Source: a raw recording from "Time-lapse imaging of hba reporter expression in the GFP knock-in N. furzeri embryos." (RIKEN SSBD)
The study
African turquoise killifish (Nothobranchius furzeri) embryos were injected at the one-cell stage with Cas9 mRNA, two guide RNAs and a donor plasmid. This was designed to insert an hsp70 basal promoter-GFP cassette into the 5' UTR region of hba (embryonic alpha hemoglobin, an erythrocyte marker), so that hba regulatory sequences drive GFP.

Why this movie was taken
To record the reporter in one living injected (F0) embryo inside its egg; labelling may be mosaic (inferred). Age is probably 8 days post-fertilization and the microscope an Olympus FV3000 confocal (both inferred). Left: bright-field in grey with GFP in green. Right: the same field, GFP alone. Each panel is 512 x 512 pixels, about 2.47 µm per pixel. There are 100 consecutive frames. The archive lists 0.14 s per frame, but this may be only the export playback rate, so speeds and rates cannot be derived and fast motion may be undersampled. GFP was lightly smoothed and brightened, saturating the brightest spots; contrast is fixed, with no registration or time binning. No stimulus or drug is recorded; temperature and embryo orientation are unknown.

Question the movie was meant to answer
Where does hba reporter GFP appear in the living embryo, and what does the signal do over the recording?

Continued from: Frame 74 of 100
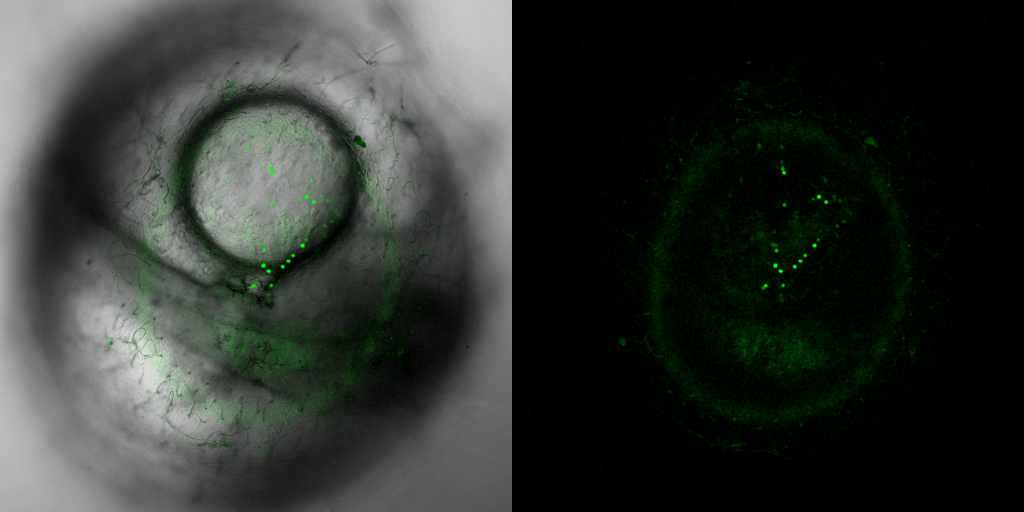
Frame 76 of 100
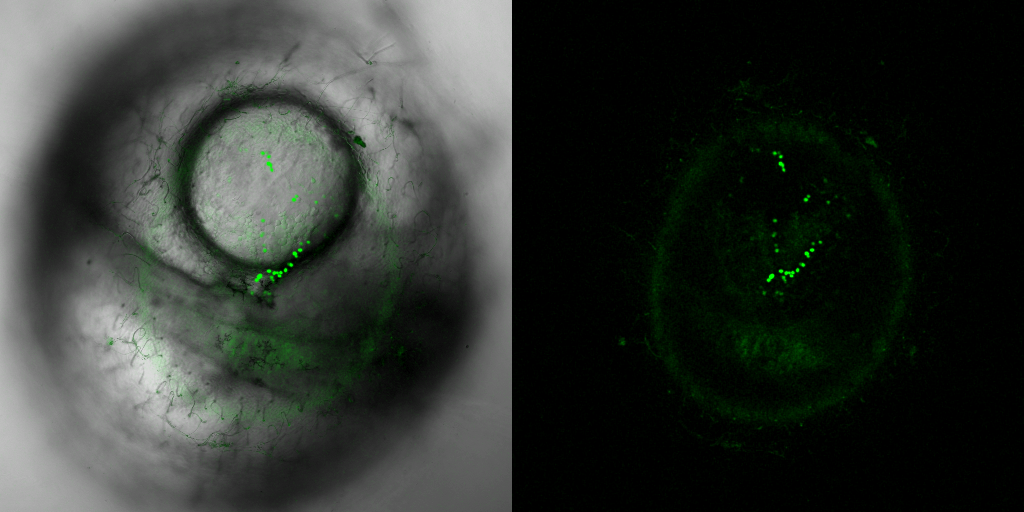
The erythrocytes refill the long arm faster than this recording can follow. Two frames ago it held a short file; then only a trio and one cell higher up remained, and now about a dozen labelled cells line its lower half and the junction. Because this arm is supplied from the junction, the train must have come in through the limbs beside the pigment. The few labelled cells visible there one frame ago could not supply it, so most probably crossed the limbs from out-of-focus vessels between frames. Similar cells in successive frames of this arm may therefore belong to different batches, whereas the slower short arm can be followed from frame to frame.

The short arm meanwhile keeps four or five cells, which advance toward the row, while a fresh group of about five enters the descending stretch. Beyond the junction, dim cells again lie in two places, supporting two inflow limbs. The faint tissue shift at the yolk's edge has died away and the droplet's rim shows no strong contraction, so circulation of already labelled blood explains the change.

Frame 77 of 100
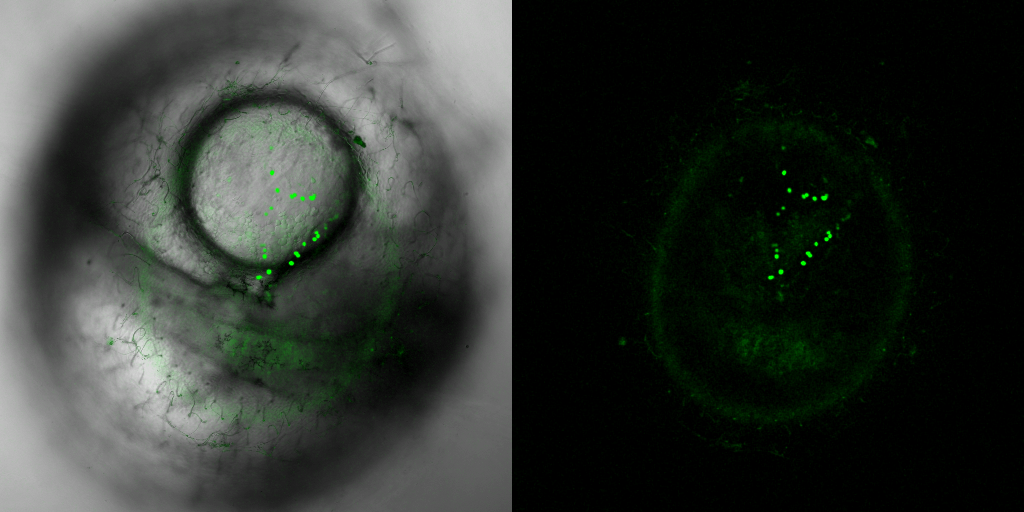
The circulation brings two streams of erythrocytes together at the start of the row. The compact group of about five labelled cells high on the descending stretch is gone. Two cells now trail toward the meeting point and five or six line the row. The group is the likely source of many of these cells. Two dimmer cells on the link to the short arm fit cells that were in the upper part of that arm one frame ago and are now arriving, although individual matches remain uncertain.

At the other end, the junction and the lowest part of the long arm have cleared to two labelled cells near the meeting of the arms, followed by a gap and a looser file higher up. That is the order expected if the dense train of the previous frame has moved on along the arm toward the bend. The limb beside the pigment shows only faint spots, so no new batch is visible behind it. Such rapid clearance argues against sustained pooling at the junction. The droplet's rim barely changes, so no large contraction is needed, although a heartbeat could still drive these bursts.

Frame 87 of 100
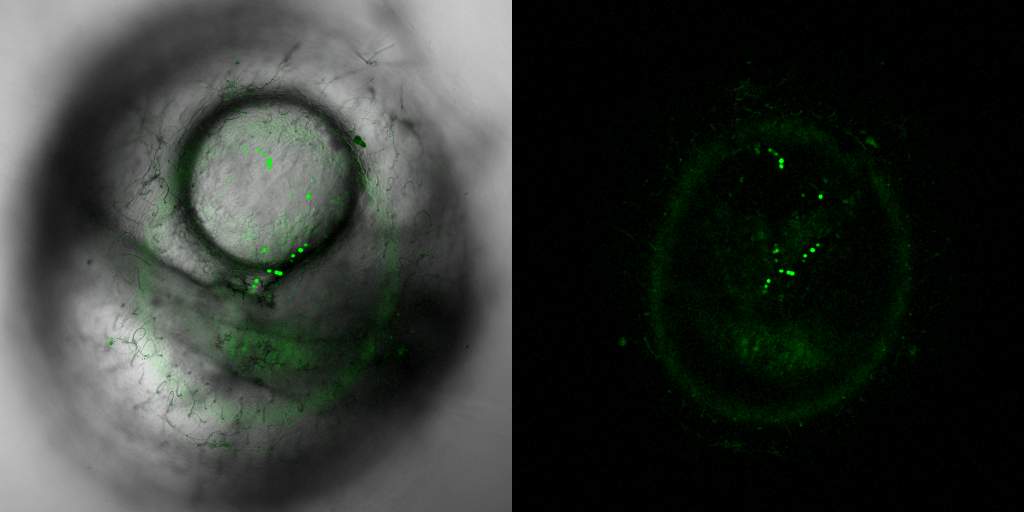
The circulation keeps loading the two arms at the junction and merging the short arm with the descending stretch at the row. The short arm fills with a file of about eight cells reaching back to the junction, its densest supply for some time, so its usual lower count does not reflect a fixed limit. Later another file in this arm becomes a chain passing through the meeting point, and one frame after that six cells line the row, again the order expected for flow out of the short arm. Between these, dim cells mark the bend at the ends of the row and the long arm, where the two streams converge. By now most of these stretches have thinned, while four or five cells enter along the feeder and descending stretch.

Beside the pigment, a short file appears in the diagonal limb, clears while cells remain at the junction, and reappears as three cells. This fits intermittent inflow, whether heart-driven or caused by batches of labelled cells. Dim spots beside this path change in number and brightness from frame to frame and tend to precede cells in the long arm, so a second inflow limb, lying deeper, remains the better reading. The droplet's rim remains steady.

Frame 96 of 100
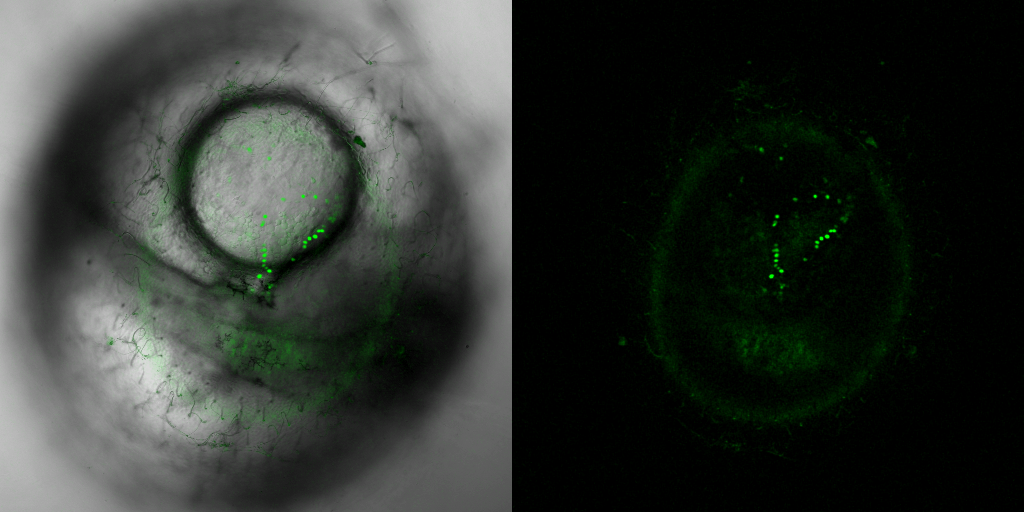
The circulation runs another full pass from the junction to the bend. Early on, a file of about ten labelled erythrocytes fills the long arm, further cells pack at the junction and then spread out. Cells reappear from the feeders down the descending stretch and, just before now, mark nearly the whole route while the junction and lower long arm are newly crowded.

By now that crowd has largely cleared. A compact train sits in the upper long arm and six to eight cells line the short arm above the junction, so the crowd has probably been shared between the two arms. The descending stretch keeps only two dim cells, and its earlier chain has probably joined the row. The limbs beside the pigment show only faint spots, so no new batch is visible yet. Rapid clearance again argues against lasting pooling.

The droplet's rim stays steady. The same paths keep being refilled and no new labelled tissue appears, so the signal reports blood transport, not changing hba expression. What drives the pulses remains unresolved.

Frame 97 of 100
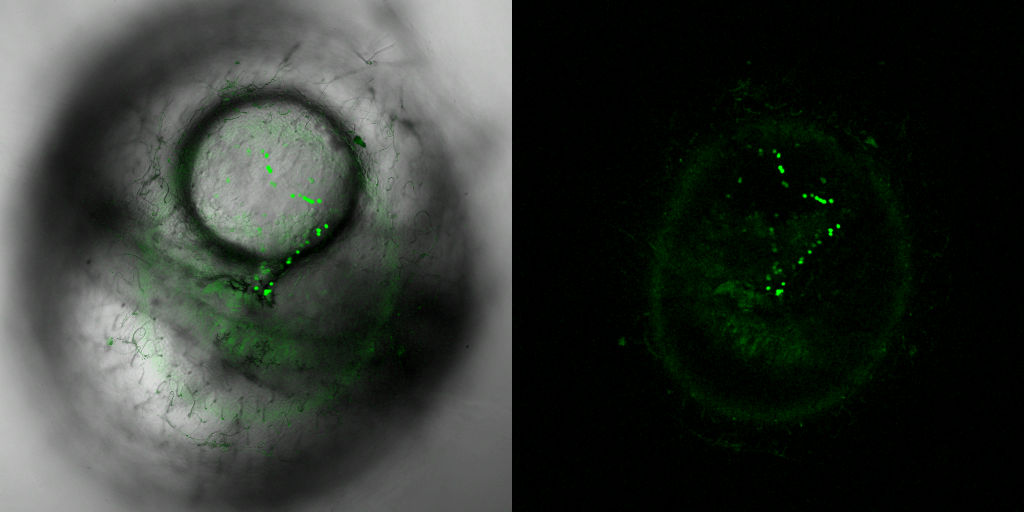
The embryo moves again, strongly for the first time since the contraction near the start, while its blood keeps circulating. Tissue on the short-arm side of the droplet shifts and refolds, the lower rim on that side lifts by about 17 µm, and the pigment beside the junction draws out into a longer strand. The chorionic filaments stay put, so the embryo or yolk sac has moved inside a stationary egg. Two such isolated movements, with only one faint stir between them, suggest a body twitch or yolk-sac contraction more than a regular heartbeat, though undersampling could hide a rhythm.

Diffuse signal spreads with this tissue and a patch appears beside the junction pigment. That is too abrupt for new hba expression; autofluorescent tissue probably moved into focus. My early note grouped the haze with the fixed ring, but the haze evidently belongs to embryonic tissue.

Erythrocytes in the short arm turn faint, probably tilted out of focus, while fresh cells occupy the descending stretch, row and long arm. A bright cluster of about five cells now shows in the second limb beside the pigment, where cells are usually dim, so the movement has probably brought this inflow vessel into focus. The movement therefore does not visibly stop flow.

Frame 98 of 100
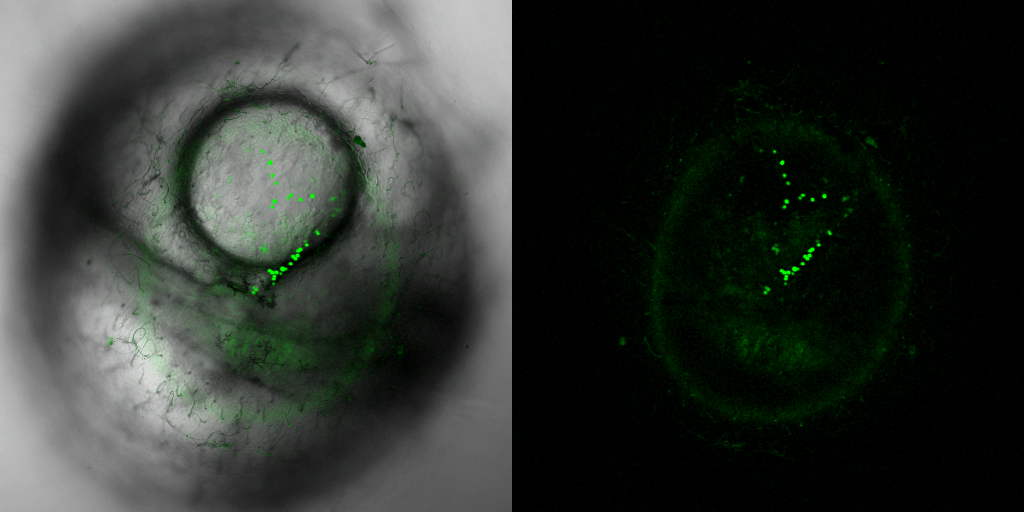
The embryo is relaxing from its movement. The lower rim of the droplet settles more than halfway back, the stretched pigment beside the junction shortens, and a sharp boundary reappears between the yolk and the tissue beneath it. The diffuse patch beside the pigment shrinks as the tissue shifts back. Such rapid fading supports autofluorescent tissue moving through focus rather than a change in hba expression. A sudden displacement followed by slower recovery fits a brief twitch or yolk-sac contraction, though the frames cannot tell which muscle or tissue acted.

Circulation continues during the recovery. About a dozen labelled erythrocytes now fill the lower long arm from the junction upward, where the cluster seen in the second limb one frame ago would be expected to go, and two or three lie in the diagonal limb beside the pigment. Above, cells descend toward the row, and two more sit at the top of the short arm beside the meeting point, fitting cells that have just climbed that arm. Farther down, the short arm shows only a faint cluster, so its supply may be interrupted or still out of focus.

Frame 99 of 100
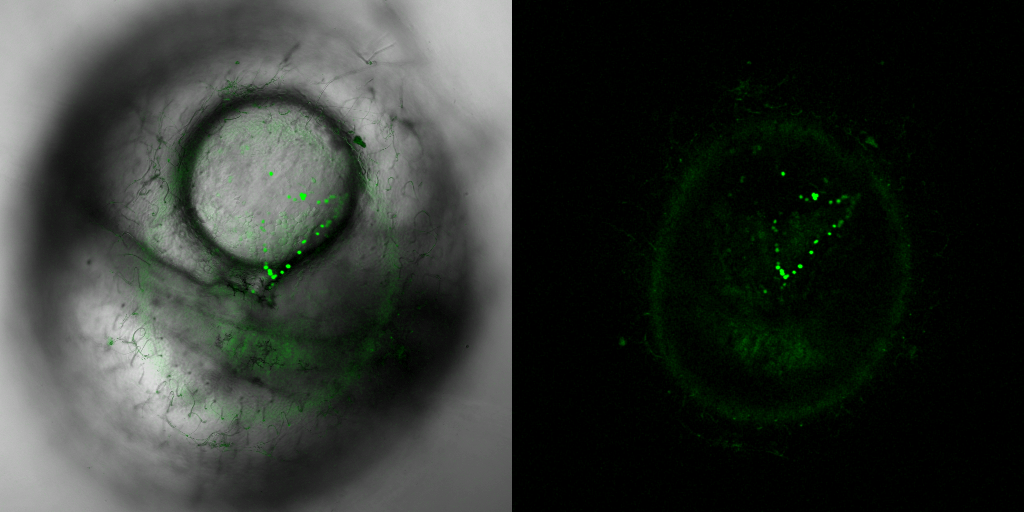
The junction is loading erythrocytes into the short arm again, so the twitch did not leave that branch blocked. A bright crowd lies at the junction with cells strung up into the lower short arm, and two dimmer cells sit higher, where the faint cluster of the previous frame would be after one ordinary step toward the row. The two cells that had been beside the meeting point are gone, and a tight group now sits in the row, consistent with their moving on together with the chain from the descending stretch, which has emptied to one cell. The dimmer upper cells suggest that this part of the short arm still lies slightly out of focus.

In the long arm, the dense train of the previous frame has given way to well-spaced cells, while dim ones mark the bend where row and long arm converge. Much of that train has probably left round the bend between frames. Only one clear cell remains in the diagonal limb beside the pigment, so the next batch is not yet visible. The droplet's rim and the tissue below barely move, so the embryo has largely settled.

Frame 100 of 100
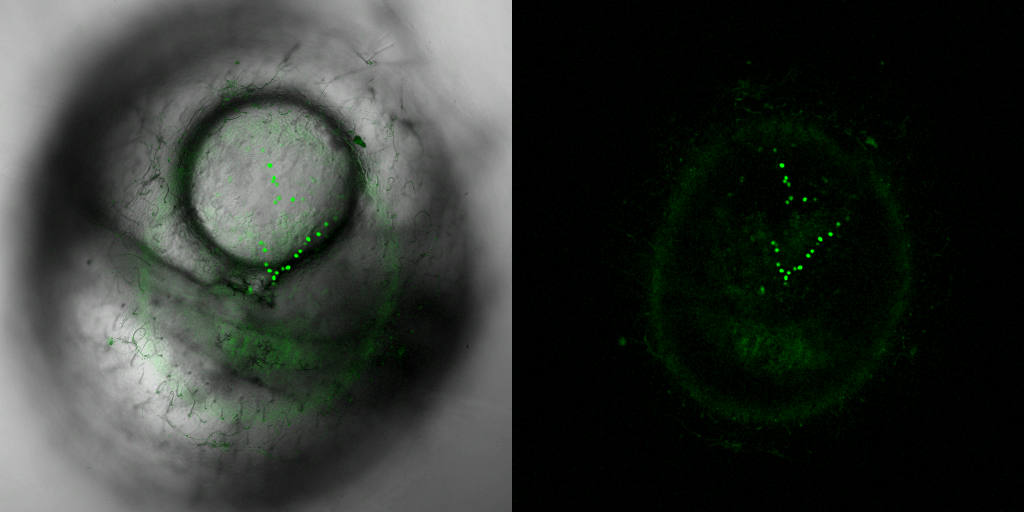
The circulation carries batches of erythrocytes from both streams to the start of the row as the junction passes on its last crowd. The descending stretch, nearly empty a frame ago, now holds about four labelled cells below the feeders. Two more at the meeting point and two entering the row fit the dim pair that was high in the short arm, joined by cells from above, while the tight group in the row and the dim cells round the bend have gone. The packed junction has loosened into single cells, with a short file in the lower short arm and a spaced file along the long arm, as expected if the crowd is being drawn into both arms. Few labelled cells lie in the limbs beside the pigment.

The embryo's tissue stays settled after its twitch. Across the movie, hba-reporter GFP appears clearly only in circulating cells, very probably erythrocytes, and the changing pattern reports their transport rather than new expression. The driver of the pulses, the labelled fraction and the accuracy of the insertion remain unresolved.

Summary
The killifish embryo's circulation carries hba-reporter cells, very probably erythrocytes, through narrow vessels over the droplet and yolk. Times are frame numbers because the true interval is uncertain. From frame 1, GFP already marks discrete cells, and by frame 3 they change places along fixed paths. Blood enters from the pigmented tissue through two short limbs that meet at a junction (frames 22, 50, 74 and 97). From there one stream climbs the short arm to the start of the row, where it joins blood coming down a descending stretch fed from above; frames 62–64 and 84–86 show this best. The other stream runs along the long arm. The row and the long arm converge at the droplet's edge, where cells fade, probably into a collecting vessel out of focus. Short-arm cells advance about 50–120 µm per frame and can be followed as a pattern; long-arm cells advance about 150–190 µm, so their batches change almost every frame. Direction rests on the average displacement of cell patterns over the whole movie, not on tracked single cells. The yolk region deforms at frame 9, after a slight stir at frame 8, and has nearly recovered by frame 10. Tissue shifts faintly at frame 74, moves strongly again at frame 97 and has largely settled by frame 99. Labelled cells keep changing position throughout, so no movement visibly stops circulation.

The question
The movie answers this partly. Clear GFP appears in circulating, erythrocyte-like cells from the start (frames 1, 3 and 11), and they repeatedly fill and leave the same vessels through frame 100 (frames 35, 61, 67, 74 and 96–100). The changing signal therefore reports transport, with no visible sign of new hba activation and no rising trend. The fixed ring and the diffuse tissue haze are probably background; frames 97–98 show the haze moving with tissue, although weak tissue expression cannot be excluded. The movie does not show when or where cells first switched on GFP, what fraction of erythrocytes is labelled, or whether insertion was precise. Erythrocyte identity rests on shape, movement and the reporter design.

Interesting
1. Erythrocytes pass the junction in trains separated by gaps (frames 46–51, 74–77 and 95–100). Heart-driven flow or mosaic labelling of steady blood could cause this. The number of cells in the short arm tends to rise and fall about every ten frames, but this is only suggestive. The gaps are clear, but their cause is not. Fast imaging of heartbeat and all blood cells, repeated in a stable F1 line, would separate these.

2. The two arms leaving the junction carry unequal traffic. Long-arm cells are packed more densely and move about two to three times as far per frame as cells low in the short arm, so the long arm probably passes several times more labelled cells. Vessel width or resistance could explain this, as could sorting where the two limbs enter. I am confident of the different speeds, less so of the counts, because focus differs. A vessel or plasma label imaged at known speed would measure it.

3. Blood passes over the oil droplet before it is collected. In other fish, the yolk syncytial layer transfers lipid from yolk and oil droplet to the embryo's blood [PMC10959951], so these vessels could serve lipid uptake as well as gas exchange; that is a guess here.

4. The embryo or yolk sac moves strongly twice, briefly and largely reversibly (frames 8–10 and 97–99), each time suddenly and with a slower return. The movement is certain; a muscle twitch or yolk-sac contraction is a guess. Longer recordings with known timing, heart imaging and a muscle-paralysing treatment could identify the source and test whether such movements alter yolk blood flow.

